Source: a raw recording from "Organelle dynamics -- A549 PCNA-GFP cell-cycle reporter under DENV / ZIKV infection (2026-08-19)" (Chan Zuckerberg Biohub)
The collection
Live A549 human lung adenocarcinoma cells with endogenously tagged PCNA-GFP were left uninfected (well B2) or infected with dengue (B3) or Zika virus (B4), both at MOI 5, and filmed in 25 fields per well to follow organelle and cell-cycle dynamics. Seeding was 70,000 cells per well.
This movie: one Zika field. Left: fluorescence, white = PCNA-GFP, which marks DNA replication foci (S-phase reporter). Right: label-free phase of the same field, one plane. No channel reports which cells are infected. 67 frames, 30 min apart, from 5 h to 38 h after infection; infection precedes the film. Scale 0.227 µm per pixel. Fluorescence is a projection that may not span the cells' whole depth, reduced in size, gamma 0.55, fixed contrast; the brightest parts can saturate. Bleaching, drift and focus are uncorrected. Fields of one well can overlap, so they are not independent replicates. The field was not chosen for what it shows and may be uneventful.

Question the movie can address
How do the PCNA signal (level, location, pattern), cell-cycle progression, and cell shape and number behave over these 33 h in a Zika-exposed well, and does anything differ from the uninfected and dengue wells?

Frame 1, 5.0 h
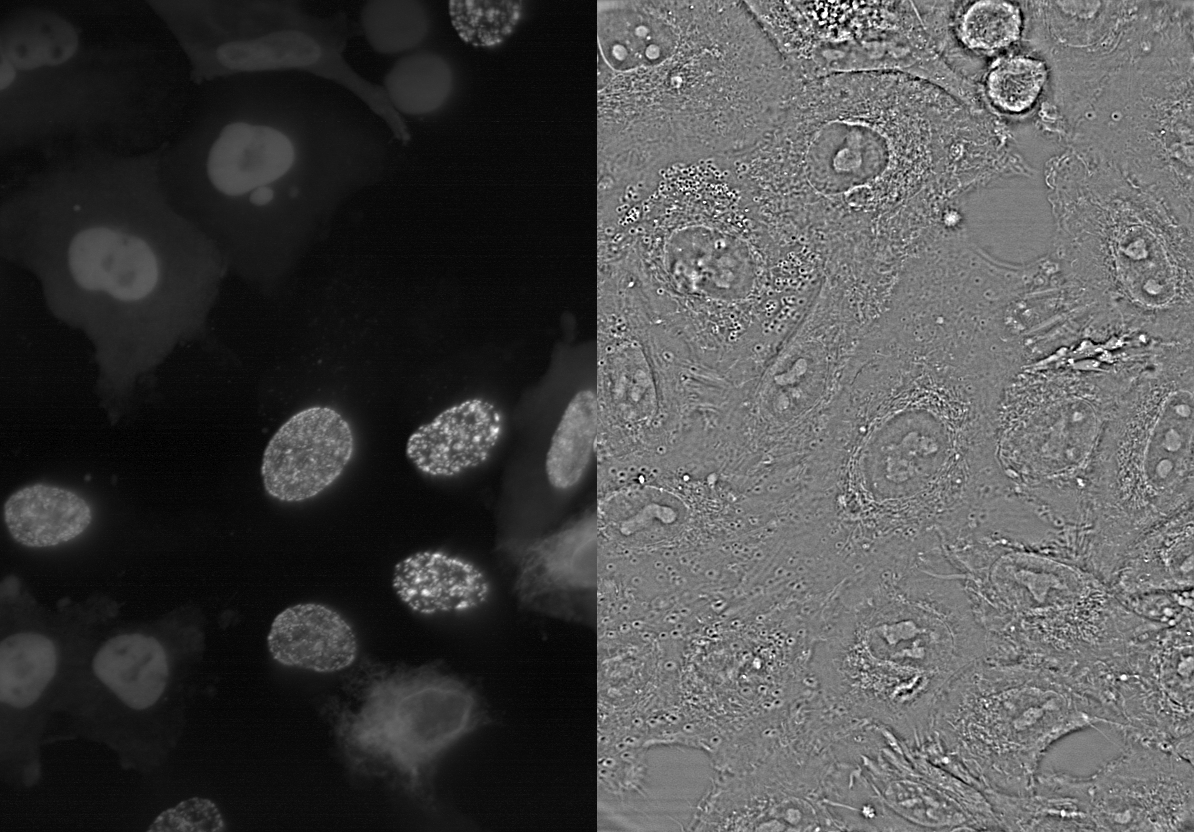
These A549 lung carcinoma cells are cycling asynchronously, and tagged PCNA shows which of them are copying DNA. PCNA is the ring-shaped clamp that holds polymerases on the template. It gathers at replication sites in S phase and is otherwise mostly diffuse in the nucleus. Zika virus, by contrast, copies its RNA on remodelled ER membranes in the cytoplasm; in other cell types it can also disturb cycle progression and cause death. The film asks whether S phase, division and survival continue after exposure, though nothing here identifies which cells are infected.

At 5 h, replication is under way in about half of the clearly labelled nuclei. Two in the close-up carry fine, dense foci, as in early S; two others carry fewer, coarser foci, suggesting mid-to-late S. The cytoplasm of these cells is nearly dark. Other nuclei hold smooth PCNA excluded from nucleoli, with faint cytoplasmic signal, fitting G1 or G2, which one frame cannot separate. In two cells, low in the field and at its edge, signal is stronger around the nucleus than inside it; the cause is unclear. Most cells are flat and spread, some rich in vesicles or droplets. Two touching round cells with diffuse PCNA may be mitotic, newly divided or dying.

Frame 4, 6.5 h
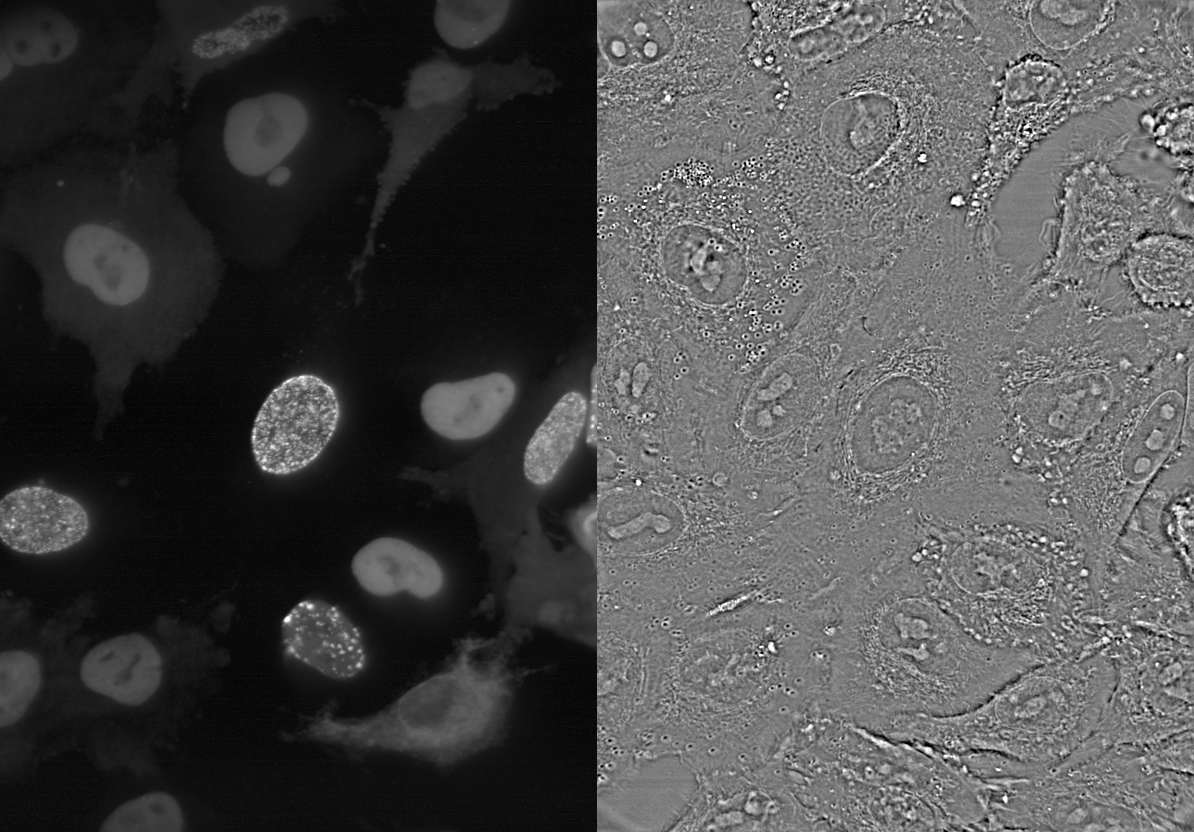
Replication is finishing on schedule in these cells, and S-phase exit is abrupt. The two nuclei with coarse foci condensed their PCNA into fewer, brighter clusters by 5.5 h, then became almost smooth by 6.0 h. The last, probably heterochromatic, regions were copied and the clamps unloaded, so these nuclei are now in G2; their neighbouring position and matched timing suggest sisters. The nucleus below follows them, going from fine foci to sparse, large ones. The large oval nucleus gains sharper foci and a peripheral rim, suggesting progress toward mid-S. The elongated cell at the top entered S, its diffuse PCNA becoming focal by 5.5 h.

The two round cells were most likely new daughters, not dying: the lower one flattened and stretched, with a visible nucleus. Nearby, a cell without detectable PCNA-GFP rounded up on retraction fibres at 6.0 h, with a plate-like midline, and seems to be two cells by 6.5 h. Fluorescence therefore reports only some cells. Nothing yet suggests viral arrest, but infection status is unknown.

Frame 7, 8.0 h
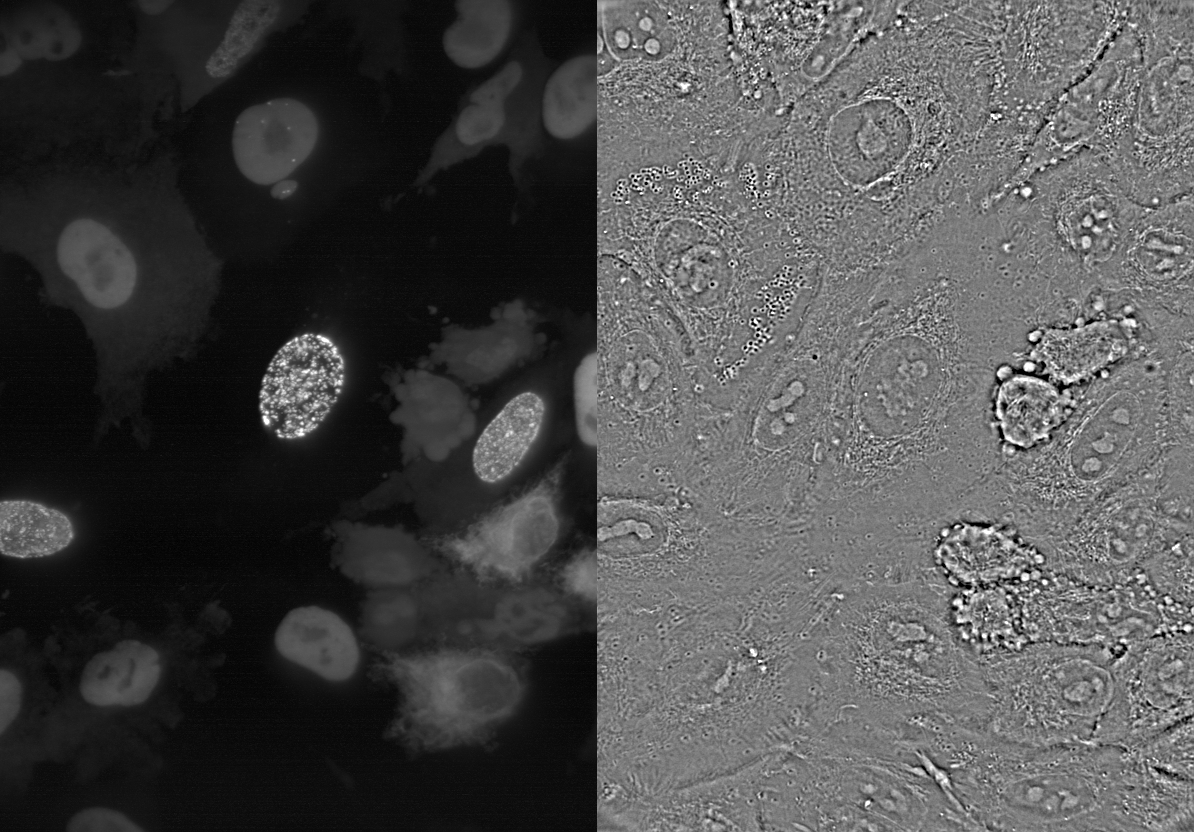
Two neighbouring cells complete mitosis almost in step. At 7.0 h both still hold smooth nuclear PCNA; by 7.5 h they have rounded up and PCNA fills each cell evenly and more dimly, as expected once the nuclear envelope breaks down and the free clamps are diluted into the cytoplasm. A darker midline marks probable metaphase chromosomes, which exclude PCNA. By 8.0 h each has become two cells; their surface blebs fit cytokinesis and respreading better than death, given the preceding plates. They appear to be the pair that lost its foci by 6.0 h, so G2 was brief, and the synchrony strengthens the sister interpretation.

The late-S nucleus below them dropped its coarse foci by 7.0 h, entering G2. The large oval nucleus is still replicating, with coarser clusters. Near the top, a smooth nucleus and its probable micronucleus gain a few foci at 8.0 h: perhaps S-phase onset, though repair is possible. The cycle is clearly still running here, but whether these cells are infected is unknown.

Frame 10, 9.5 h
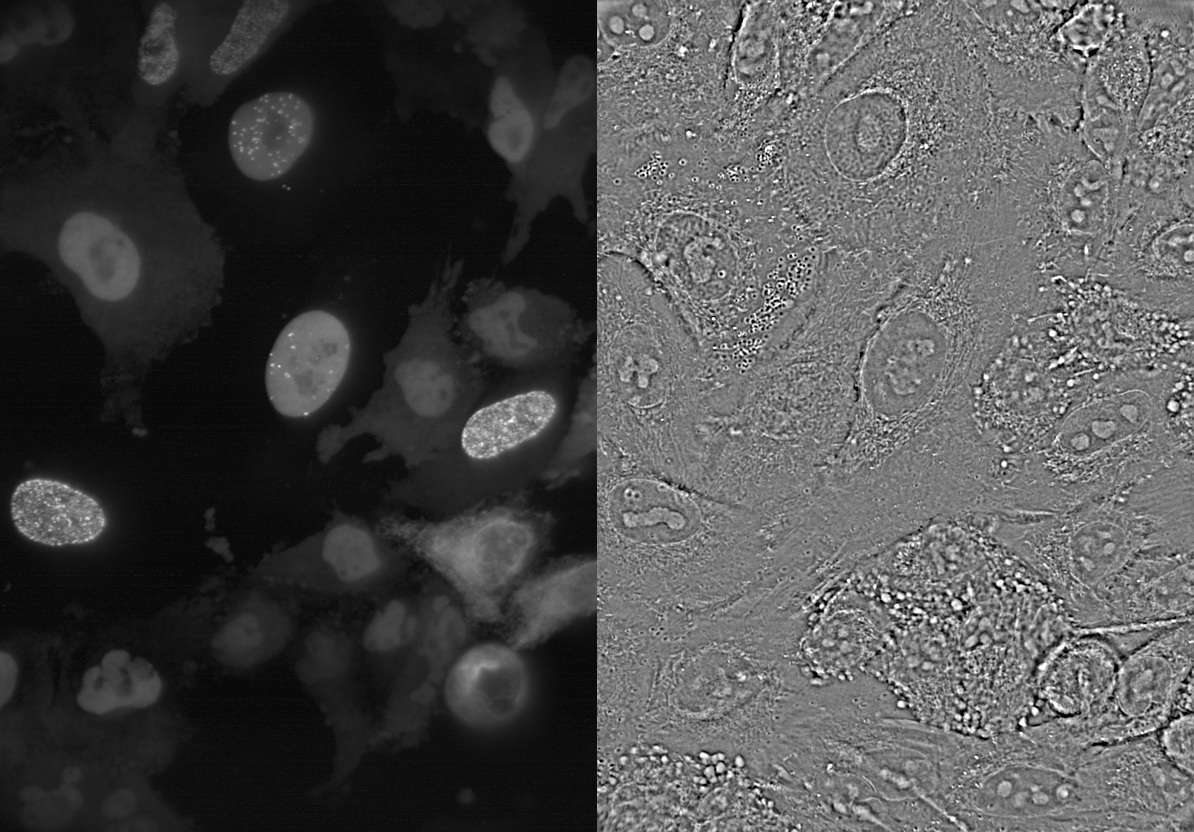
The large oval nucleus finishes copying its genome. Its PCNA gathers into fewer, bigger clusters through 9.0 h, leaving the nucleoplasm dark because most clamps are loaded on late-replicating, probably heterochromatic DNA. By 9.5 h the clamps have been released back into a smooth pool, with only a few peripheral foci left to finish.

The former late-S cell below it divides: rounded with a probable metaphase plate at 8.5 h, two blebbing daughters at 9.0 h, respreading by 9.5 h. It lost its foci by 7.0 h, so its G2 was again short, about 1.5 h. The earlier pair's daughters flatten and concentrate PCNA in rebuilt nuclei, and a cell at the lower edge also appears to divide.

Near the top, the smooth nucleus keeps gaining foci, favouring replication over repair, though they are sparse for early S. Its micronucleus keeps only faint dots, perhaps because its envelope ruptured. A cell with perinuclear signal rounds up with uneven fluorescence: mitosis or early death. General cycle arrest remains unsupported.

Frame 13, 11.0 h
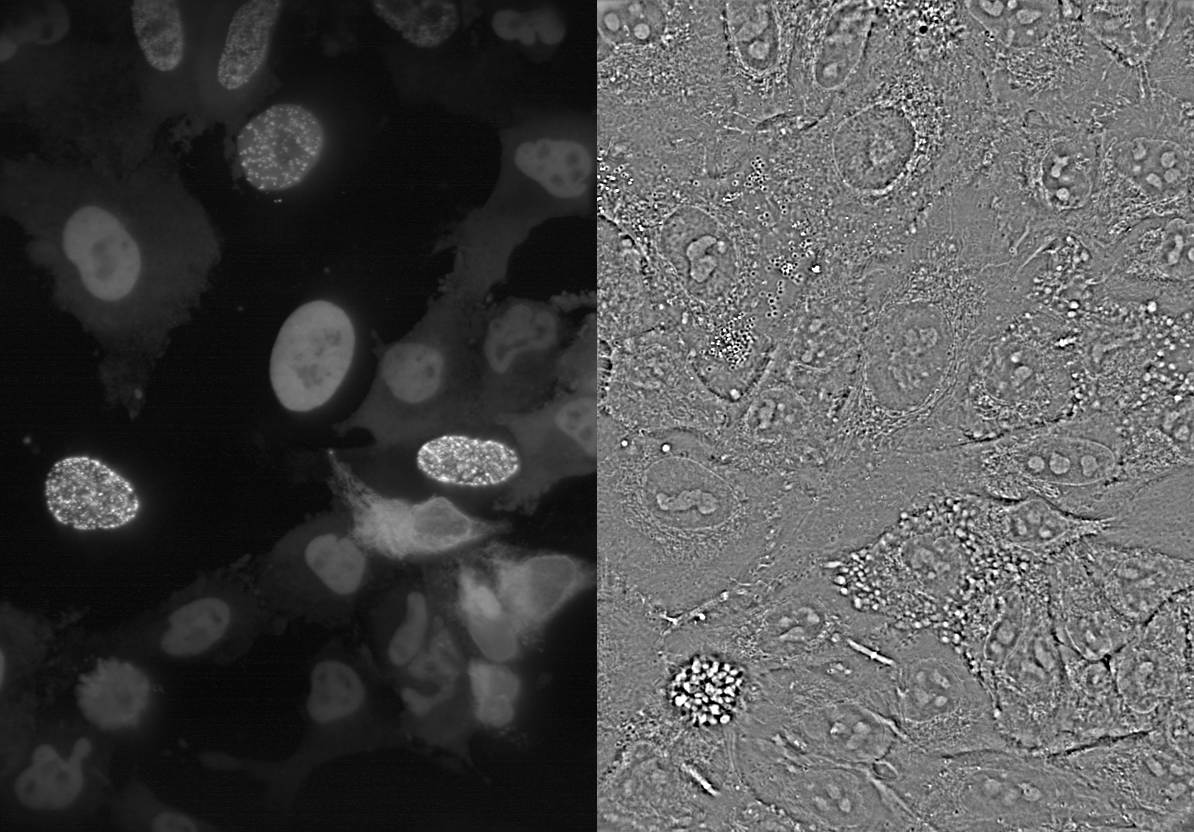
Division continues, but one cell now dies. The lower cell with a deeply lobed nucleus keeps that shape through 10.0 h, loses its outline at 10.5 h and is a compact cluster of blebs by 11.0 h. This resembles apoptosis, with actomyosin contraction driving the blebbing. The lobed nucleus hints at earlier mitotic error; Zika is possible, but one death cannot show it.

The perinuclear-signal cell that rounded was dividing, and mitosis resets where its PCNA sits. Its two round daughters at 10.0 h still carry most of the signal around dimmer nuclei at 10.5 h; by 11.0 h PCNA fills smooth nuclei that outshine the cytoplasm. The reporter in this lineage can therefore be imported, so a permanently mislocalised fusion is unlikely; the mother may have held it outside the nucleus by binding or blocked import. A cell without detectable PCNA-GFP also divides, rounding at 10.0 h and leaving two flattened, nucleated daughters.

The large oval nucleus loses its last foci between 10.5 and 11.0 h, completing S phase and entering G2. Two other nuclei keep replicating, their foci coarsening toward probable mid-S. The upper nucleus fills with foci, strengthening the case for replication over repair.

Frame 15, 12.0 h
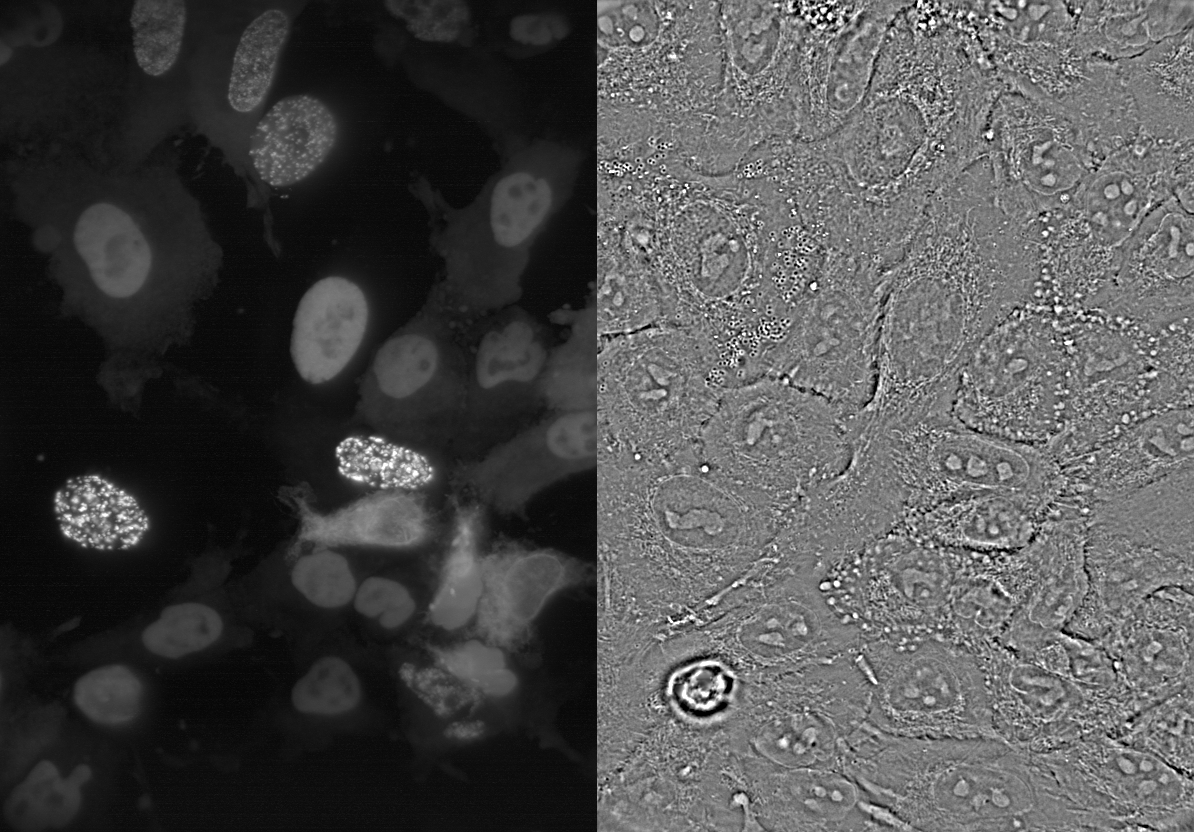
Replication is advancing in the two brightest nuclei: their PCNA gathers from fine foci into larger, well-separated clusters over darkening nucleoplasm, fitting mid-to-late S, as clamps move onto later-replicating DNA. The large oval nucleus stays smooth, presumably in G2, with no rounding about an hour after its last foci.

A misshapen lower nucleus was faint and smooth at 11.0 h. By 11.5 h it is full of granular PCNA, and a detached fragment beside it shows the same change, both persisting at 12.0 h. Both probably entered S together, which would mean this fragment still imports replication factors, unlike the earlier micronucleus. The irregular clumps also allow repair or chromatin collapse.

The blebbing cell draws in its blebs and becomes a small, refractile sphere by 12.0 h. It has a coarse interior and no chromosome plate, and it is clearly smaller than the 20 µm-wide mitotic cells seen earlier. That fits apoptotic shrinkage better than mitotic rounding. Its PCNA stays fairly even, so the membrane has not obviously leaked. The daughters of the perinuclear-signal cell keep smooth, bright nuclei.

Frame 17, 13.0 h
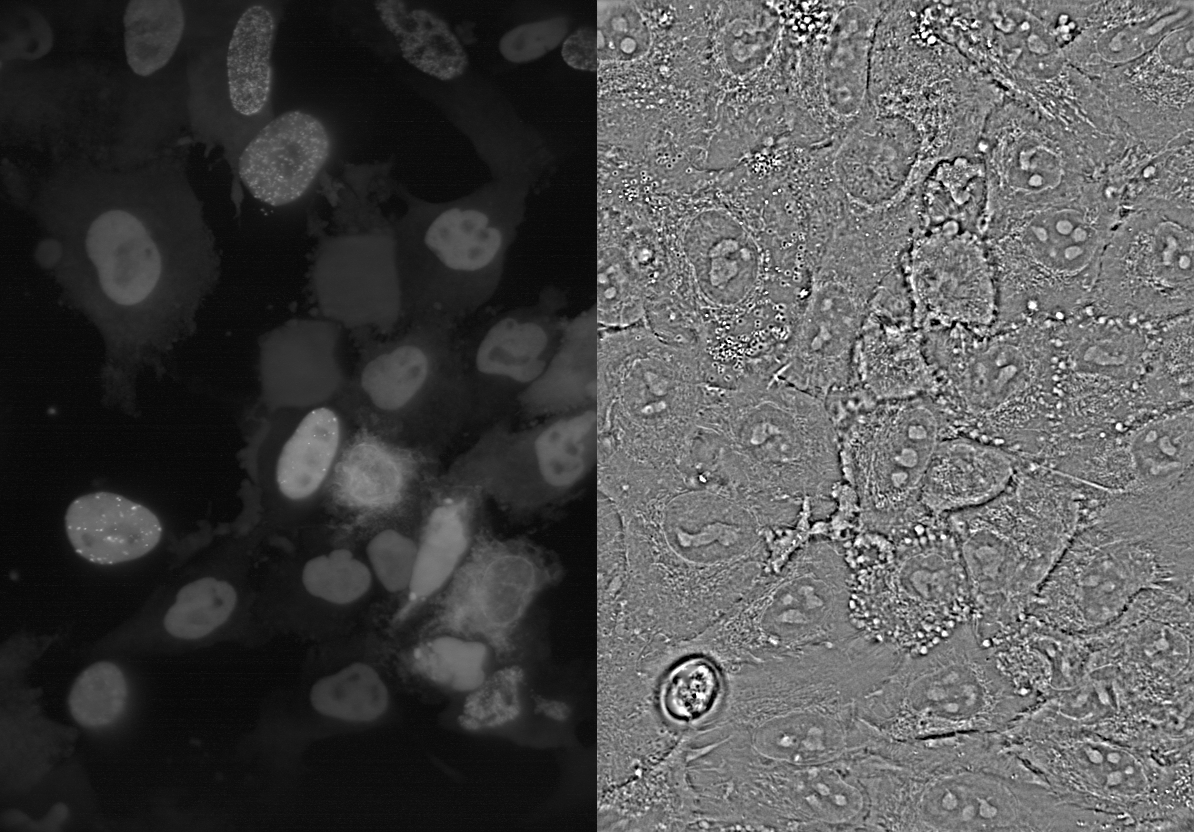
The large oval nucleus's cell divides, ending a G2 of about 1 to 1.5 h. By 12.5 h its PCNA has spread evenly and dimly through a contracted cell body, so the nuclear envelope has broken down. By 13.0 h two box-shaped, granular daughters lie end to end with PCNA still diffuse. The mother never fully rounded, keeping long processes at both ends, perhaps because neighbours confined it or adhesions persisted.

The two brightest nuclei complete S phase almost together: their PCNA fills large clusters at 12.5 h, then by 13.0 h returns to a smooth pool with a few small foci as the last clamps unload. A nucleus at the upper edge also becomes smooth.

The compact sphere has neither divided nor formed a clear plate about 2 h after contracting, longer than the mitoses seen here. Death or mitotic arrest now seems likelier than normal division, though it retains PCNA. The misshapen nucleus and its fragment stay granular, so replication, repair and chromatin collapse remain unresolved.

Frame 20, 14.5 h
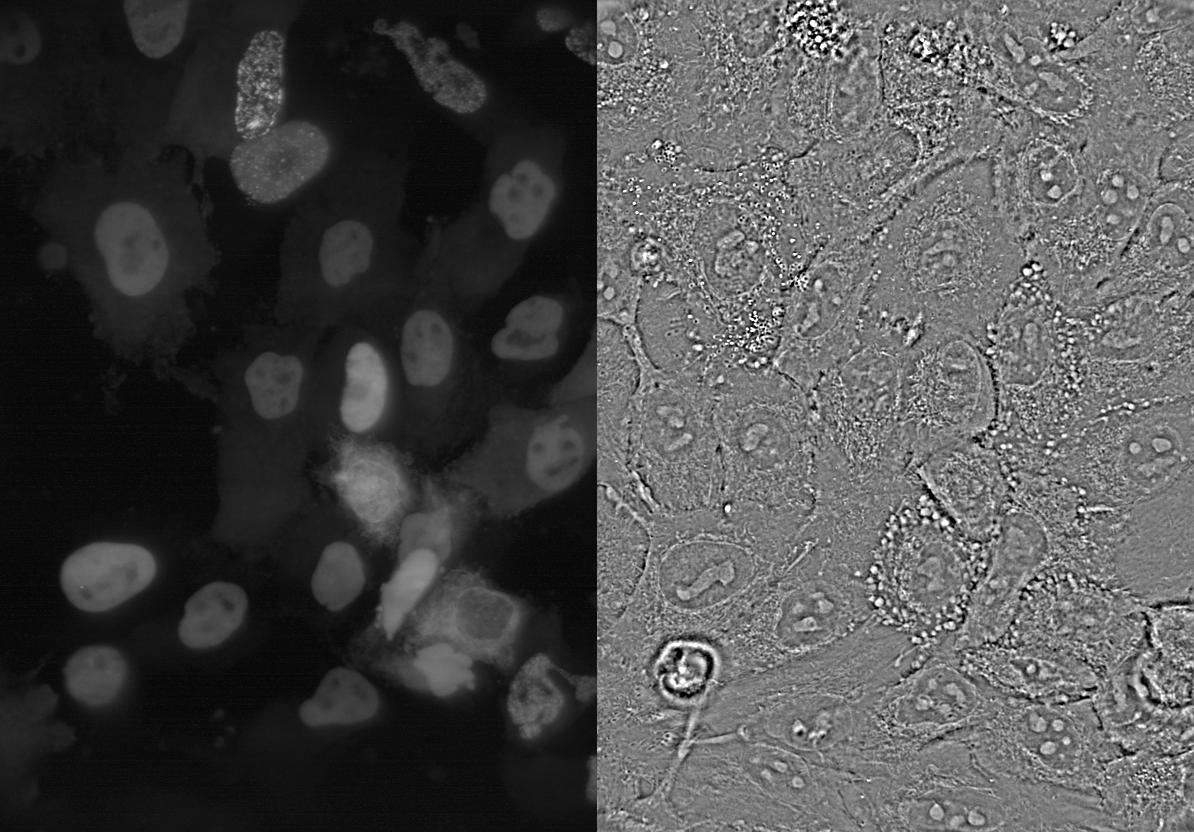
The large oval nucleus's daughters rebuild their nuclei and enter G1. At 13.0 h their PCNA was diffuse; by 13.5 h faint, lobed nuclei are reappearing, and by 14.5 h they are smooth, with visible nucleoli, as the cells flatten. The new envelopes are importing PCNA again. By contrast, the neighbouring perinuclear-signal cells still hold a fibrous cytoplasmic signal, which probably reflects abnormal retention or a faulty fusion rather than a mitotic stage.

The two brightest nuclei unload their last clamps: one is smooth by 14.0 h, the other has about one focus at 14.5 h, so both should now be in G2. At the top, the elongated nucleus's foci coarsen, fitting mid-S, while its neighbour's fade, perhaps through focus.

The compact sphere still has not divided after about 3.5 h. Beside the misshapen nucleus, a retracted cell edge appears at 14.0 h; if it belongs to that cell, nuclear PCNA that stays granular argues against ordinary mitotic rounding.

